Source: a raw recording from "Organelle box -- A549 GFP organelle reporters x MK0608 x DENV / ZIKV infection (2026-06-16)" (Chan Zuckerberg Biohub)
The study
Live A549 human lung adenocarcinoma cells, each well carrying one GFP organelle marker and one mCherry virus reporter, are filmed with or without dengue or Zika virus, and with the antiviral MK-0608 (blocks viral genome replication) or its solvent DMSO.

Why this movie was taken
It is one of nine fields of the uninfected, 30 µM MK-0608 condition with this marker, a drug control without virus; fields of one well may overlap and are not independent replicates. Top left: GFP-TOMM20 (mitochondrial outer membrane). Top right: label-free phase, one plane. Bottom left: mCherry pAL40, a dengue infection sensor; from general knowledge, not the record, such sensors are anchored in the endoplasmic reticulum and move to the nucleus when cut by viral protease. Bottom right: merge, GFP green, mCherry magenta. Spinning-disk confocal, 0.353 µm per pixel; four frames at 0, 6, 12 and 18 h after the first. GFP is a maximum projection that may not span the whole cell depth. Fluorescence is reduced in size, gamma 0.7, with fixed contrast; the brightest parts can saturate. Bleaching, drift and focus are uncorrected. Cells can move, divide or detach unseen between frames.

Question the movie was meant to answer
Without virus but with the drug, do the mitochondria, the sensor's distribution and the cells change over 18 h, and if so how?

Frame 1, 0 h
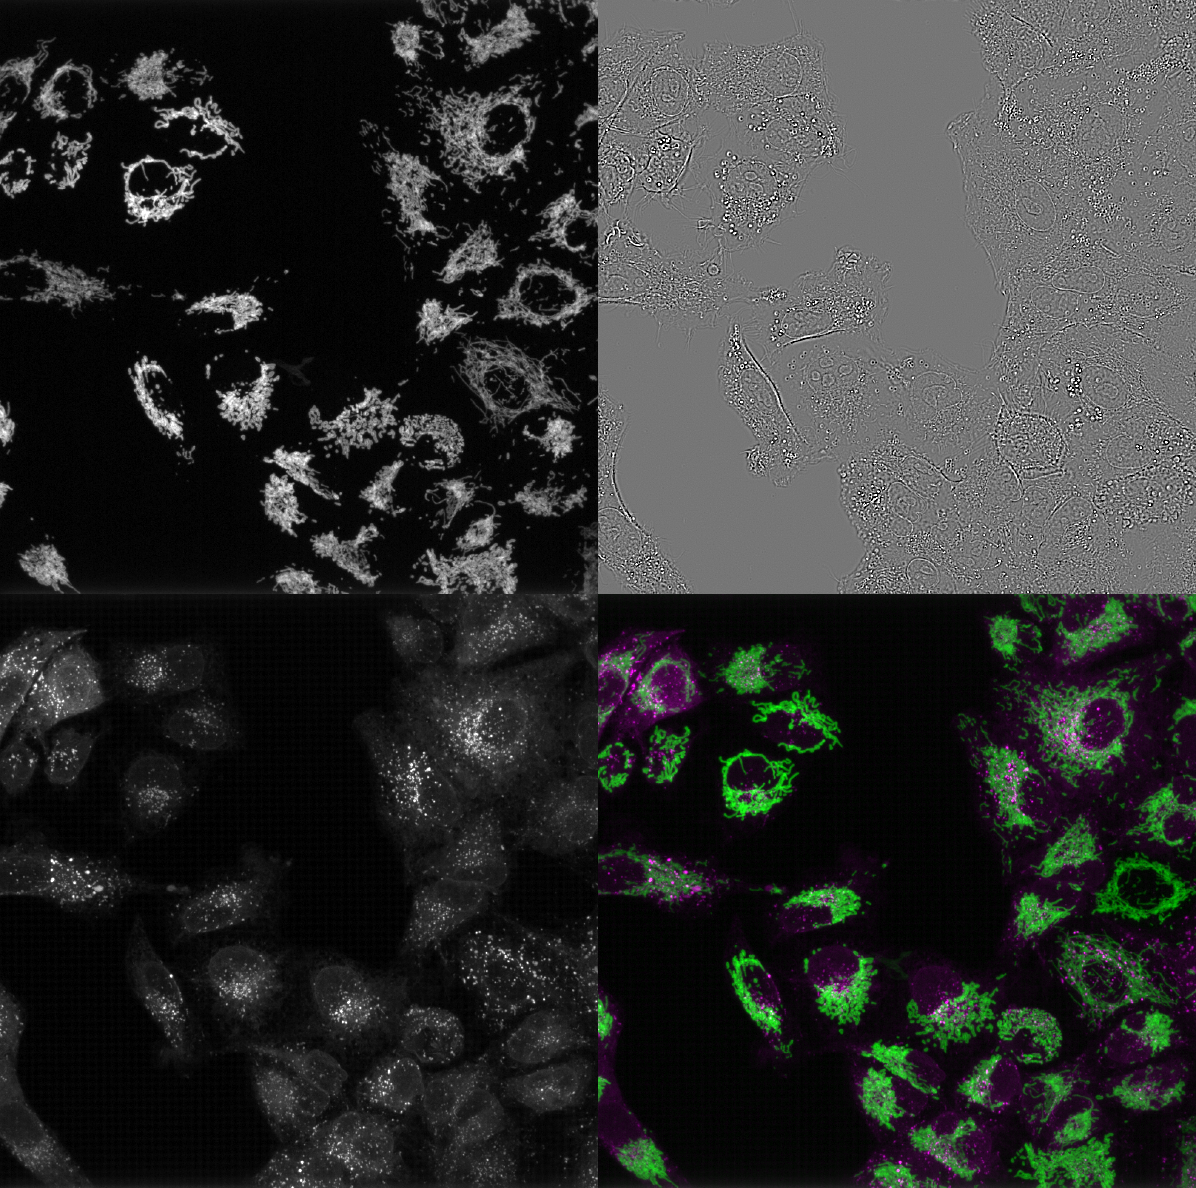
These A549 lung epithelial cells carry GFP on TOMM20, a subunit of the outer-membrane import complex, so the marker outlines mitochondria whose form reflects the balance of fusion, fission and transport along microtubules. MK-0608 is an adenosine analogue that stops viral RNA synthesis. Some related 2′-C-methyl nucleosides can also be used by mitochondrial RNA polymerase, so this virus-free control asks whether the drug alone disturbs mitochondria or makes the sensor look activated.

At this first time point the cells are attached and well spread, with visible nuclei and nucleoli, forming a loose sheet around open substrate into which they could move or divide. Their mitochondria cluster around or to one side of the nucleus but differ between neighbours: one cell at the sheet's right has long, fine filaments, several lower cells have short, thick rods, and an isolated upper-left cell has bright, thick tubules ringing its nucleus. With no untreated cells or earlier frame here, this variety cannot be attributed to the drug.

The sensor shows a cytoplasmic haze and many perinuclear puncta, probably reporter in lysosomes or aggregates. Several nuclei also carry signal despite the absence of virus, so nuclear mCherry alone cannot mean viral protease activity; this is the baseline for later comparison.

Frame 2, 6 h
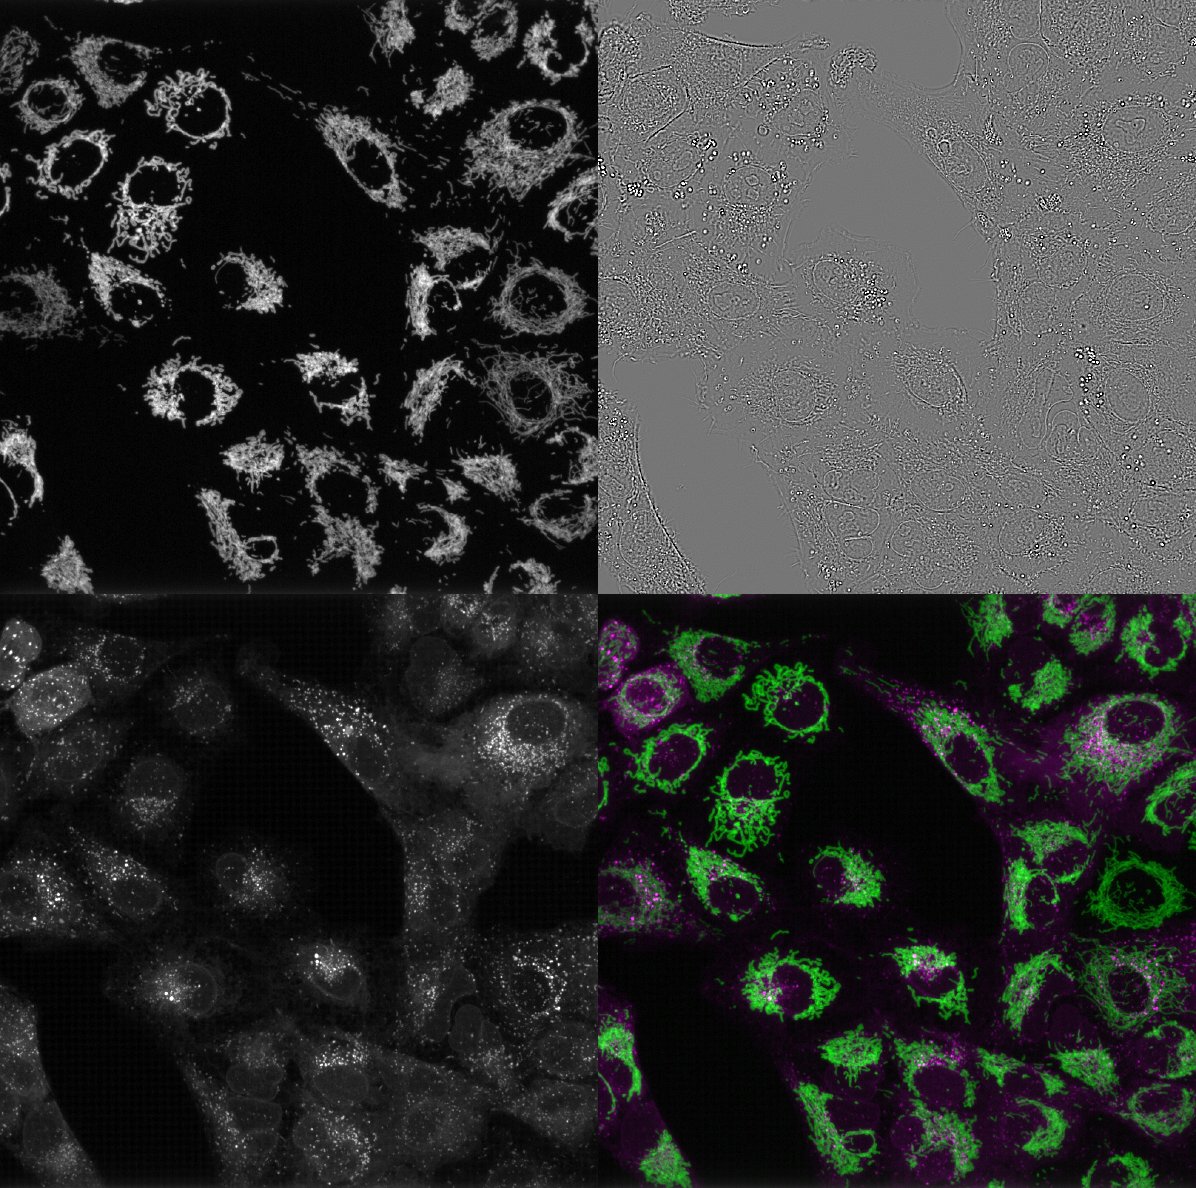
The cells are closing the open substrate by spreading and migrating, so the drug has not stopped adhesion or motility over these 6 h; bare substrate falls from about 30% of the field to 18%. The thin chain of cells that already separated an upper gap from a lower-left one at 0 h has broadened into a band, and one cell at its upper edge carries a thin, broad lamella, probably driven by actin assembly. A cell at the right margin of the upper gap has stretched into a long process, with mitochondria and sensor puncta along it, that reaches the cells on the far side and divides the upper gap in two.

The mitochondrial networks have rearranged rather than collapsed. The right-hand cells keep long filaments, while several lower cells, dominated by short rods earlier, now show more connected tubules and more mitochondria curving around nuclei. A shift toward fusion could explain this, but so could flatter cells, focus, or different cells entering view; six hours is too long to trace most of them individually.

The sensor keeps its perinuclear puncta and varies between cells. Many nuclei remain dimmer than the surrounding cytoplasm, with no field-wide move into nuclei, so the drug produces no obvious false activation so far.

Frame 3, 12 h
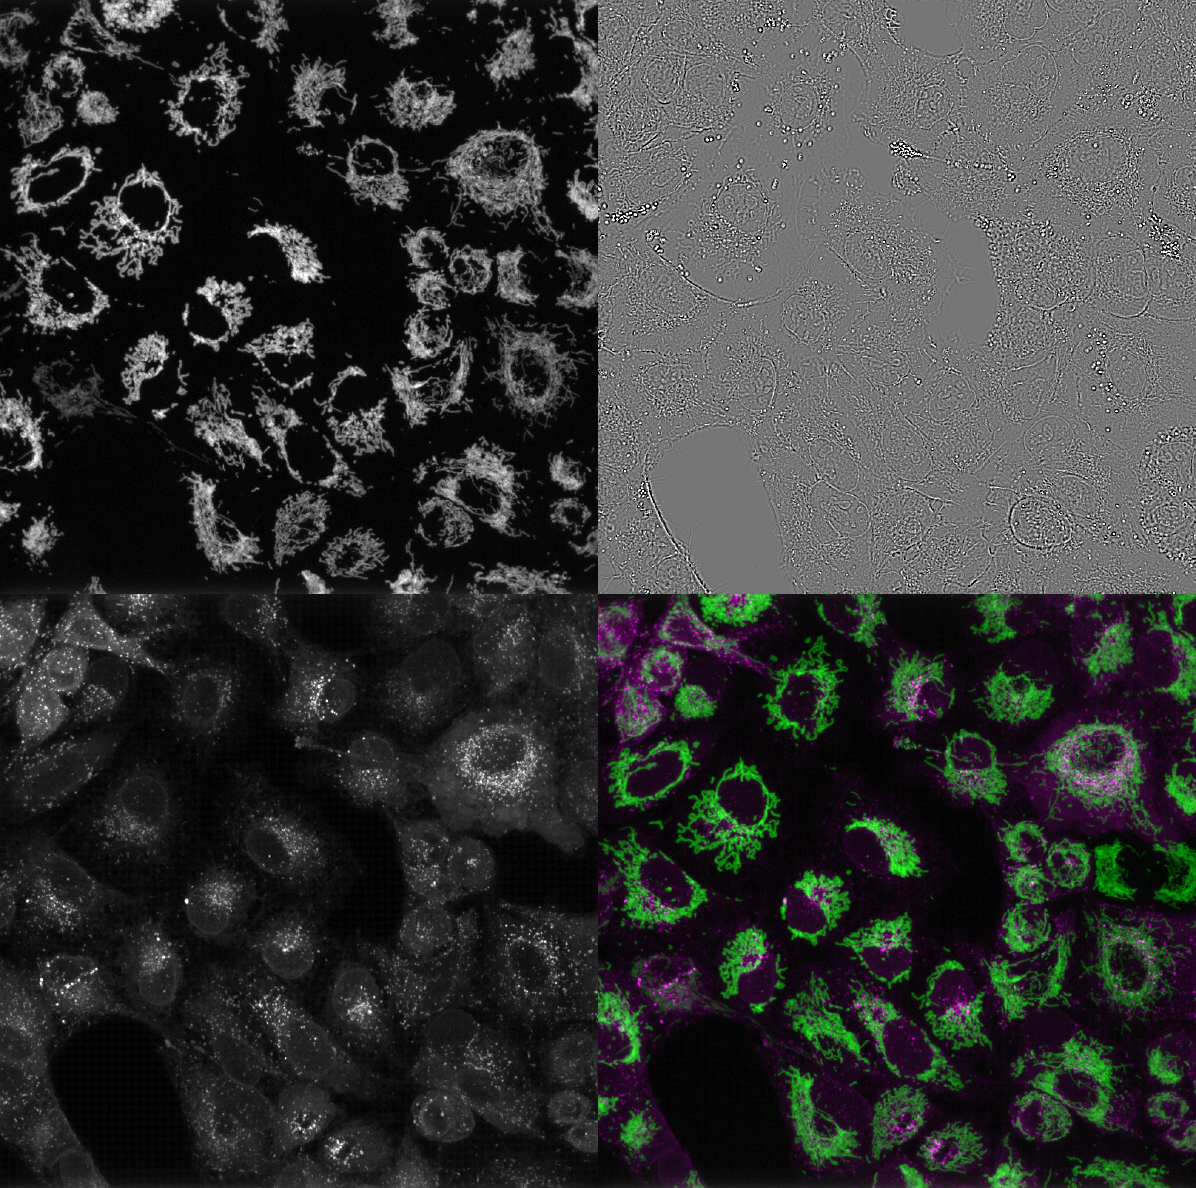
The sheet is still filling its gaps, now apparently by division as well as migration, so the drug has not stopped proliferation. The clearest evidence is at the right: a cell with almost no sensor and a ring of long mitochondrial filaments at 6 h has been replaced by two sensor-poor cells with mirror-image mitochondria, very probably its daughters. Beside them, a cluster of small, compact cells occupies the place of two larger ones, which also suggests recent divisions. In the lower group one cell has rounded up with a sharp, retracted edge, so it may be entering or leaving mitosis, though no clear mitotic figure is resolved. Cells have moved into the middle, leaving only narrow strips of the upper gap; the lower-left gap has shrunk less.

Mitochondria remain varied, with thick, short tubules in several central cells and finer filaments elsewhere. The shift toward connected tubules suggested at 6 h has not become general.

The sensor keeps its perinuclear puncta. Some central nuclei show diffuse signal rivalling their thin surrounding cytoplasm, perhaps through cell thickness or leaky localization; without virus, this is background rather than infection.

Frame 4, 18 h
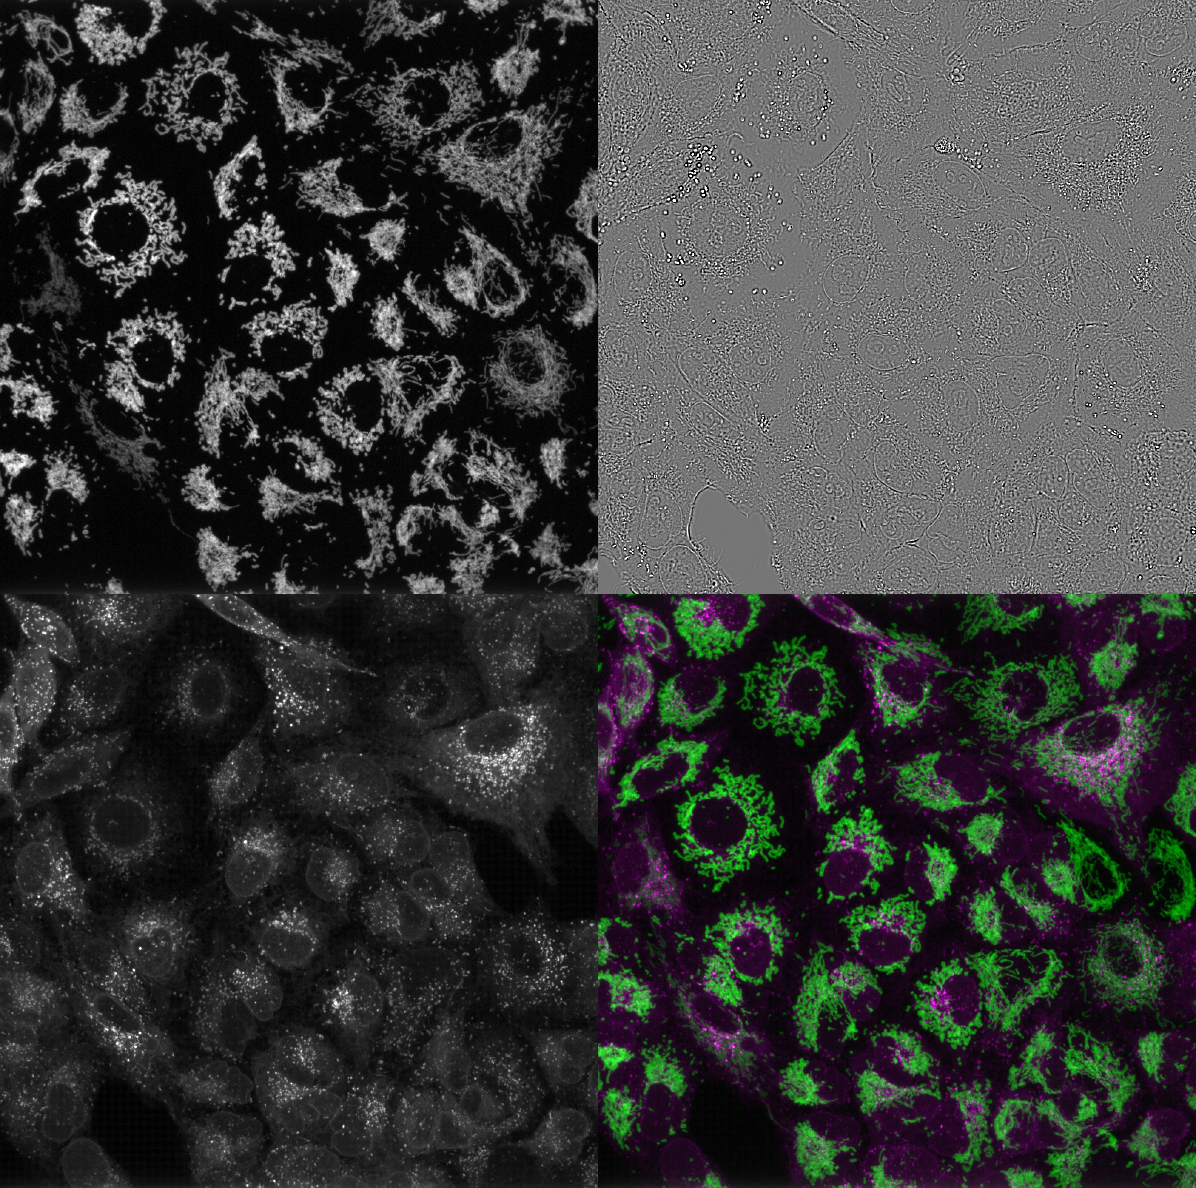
The sheet is nearly confluent, with only about 2% of the field still bare, so the drug-treated cells have kept migrating and probably dividing through 18 h, with no widespread loss. The central strip has closed, apparently as the compact cells on its right edge spread into it, and the lower-left gap is much smaller. The sensor-poor pair persists and has elongated. In the lower group, two compact cells lie side by side where a rounded cell lay at 12 h, possibly its daughters. On the left, two cells with dim TOMM20 are now in view; one lay nearby at 12 h and another dim cell was already at the field's edge, so migration explains them at least as well as division.

Mitochondria have become modestly shorter, mostly in individual cells. The large upper-left cell's tubules are shorter, more contorted and spread all around its nucleus, continuing a gradual change since 0 h, but many remain branched and connected. The right-hand cell that began with the longest filaments now has a denser, shorter network, whereas the sensor-poor pair keeps long filaments. This suggests more fission or less fusion in some cells, though crowding, cell shape, light stress or the drug could each contribute.

Sensor puncta stay perinuclear and the large cell with the densest puncta keeps a dark nucleus, although some nuclei carry diffuse background. The drug therefore causes no obvious field-wide sensor activation.

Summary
A549 cells close open substrate by spreading, migrating and probably dividing. Their TOMM20-marked mitochondria are reshaped by fusion, fission and microtubule transport. At 0 h a chain of cells separated an upper gap from a lower-left one, and about 30% of the field was bare. By 6 h that chain had broadened, one cell carried a broad lamella and another reached a long process across the upper gap. By 12 h only strips of the upper gap remained, and a sensor-poor cell had been replaced by two with mirror-image mitochondria, very probably daughters. By 18 h only about 2% was bare.

Mitochondria varied from cell to cell throughout. Several lower cells looked more connected at 6 h, but this did not become general. By 18 h mitochondria were modestly shorter in some cells, including the large upper-left cell and the right-hand cell that began with the longest filaments, while the sensor-poor pair kept long filaments. The sensor, anchored in the endoplasmic reticulum from general knowledge, kept perinuclear puncta over a cytoplasmic haze. Some nuclei carried diffuse signal from 0 h onward.

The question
Partly answered. The cells clearly changed: gaps closed across all four frames and division is strongly suggested at 12 h, so this drug dose permits adhesion, motility and probably proliferation. Two uninfected DMSO fields also closed most of their gaps, from 37–45% to 8–14% bare. Mitochondria changed modestly and unevenly, with a slight overall shortening between 12 and 18 h; networks did not collapse. Neither a second drug field from this well nor the two DMSO fields showed a comparable shortening, and this field ended close to their level, so a general drug effect is not supported. The sensor showed no field-wide nuclear shift, and the large cell with the densest puncta kept a nucleus darker than its cytoplasm. In an infected DMSO field, by contrast, about 30 nuclei filled brightly with sensor by 12–18 h, so a shift of that size would have been seen.

The movie cannot say what shortened mitochondria in individual cells, or whether the drug altered growth rate or respiration. The comparison covers few fields, those from one well are not independent, and sparse frames could hide deaths or brief changes.

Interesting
Sensor level seems to be inherited. The sensor-poor cell's probable daughters are also sensor-poor at 12 and 18 h, perhaps through a silenced or missing transgene. Such a lineage could be infected without reporting it. I am fairly confident of the low signal, less of the cause. Infecting the line and staining viral protein in sensor-poor cells would test this.

Two upper-left cells combine thick mitochondria with many refractile granules in phase, which lie largely toward the cell periphery at 18h. These are more likely lipid droplets than lamellar bodies: in one long-term A549 culture study droplets showed no lamellar structure at day 11 but did at day 21 (PMC5085087). A metabolic link to mitochondrial shape is a guess. Neutral-lipid and lamellar-body dyes, with per-cell shape measurements in drug and DMSO wells, would test it.

The large right-hand cell with the densest sensor puncta apparently persists undivided for 18 h while neighbours probably divide. It could be slow-cycling, senescent or polyploid; my confidence is low because 18 h may be less than one cycle. Longer filming with a cell-cycle reporter and DNA-content staining would distinguish these.

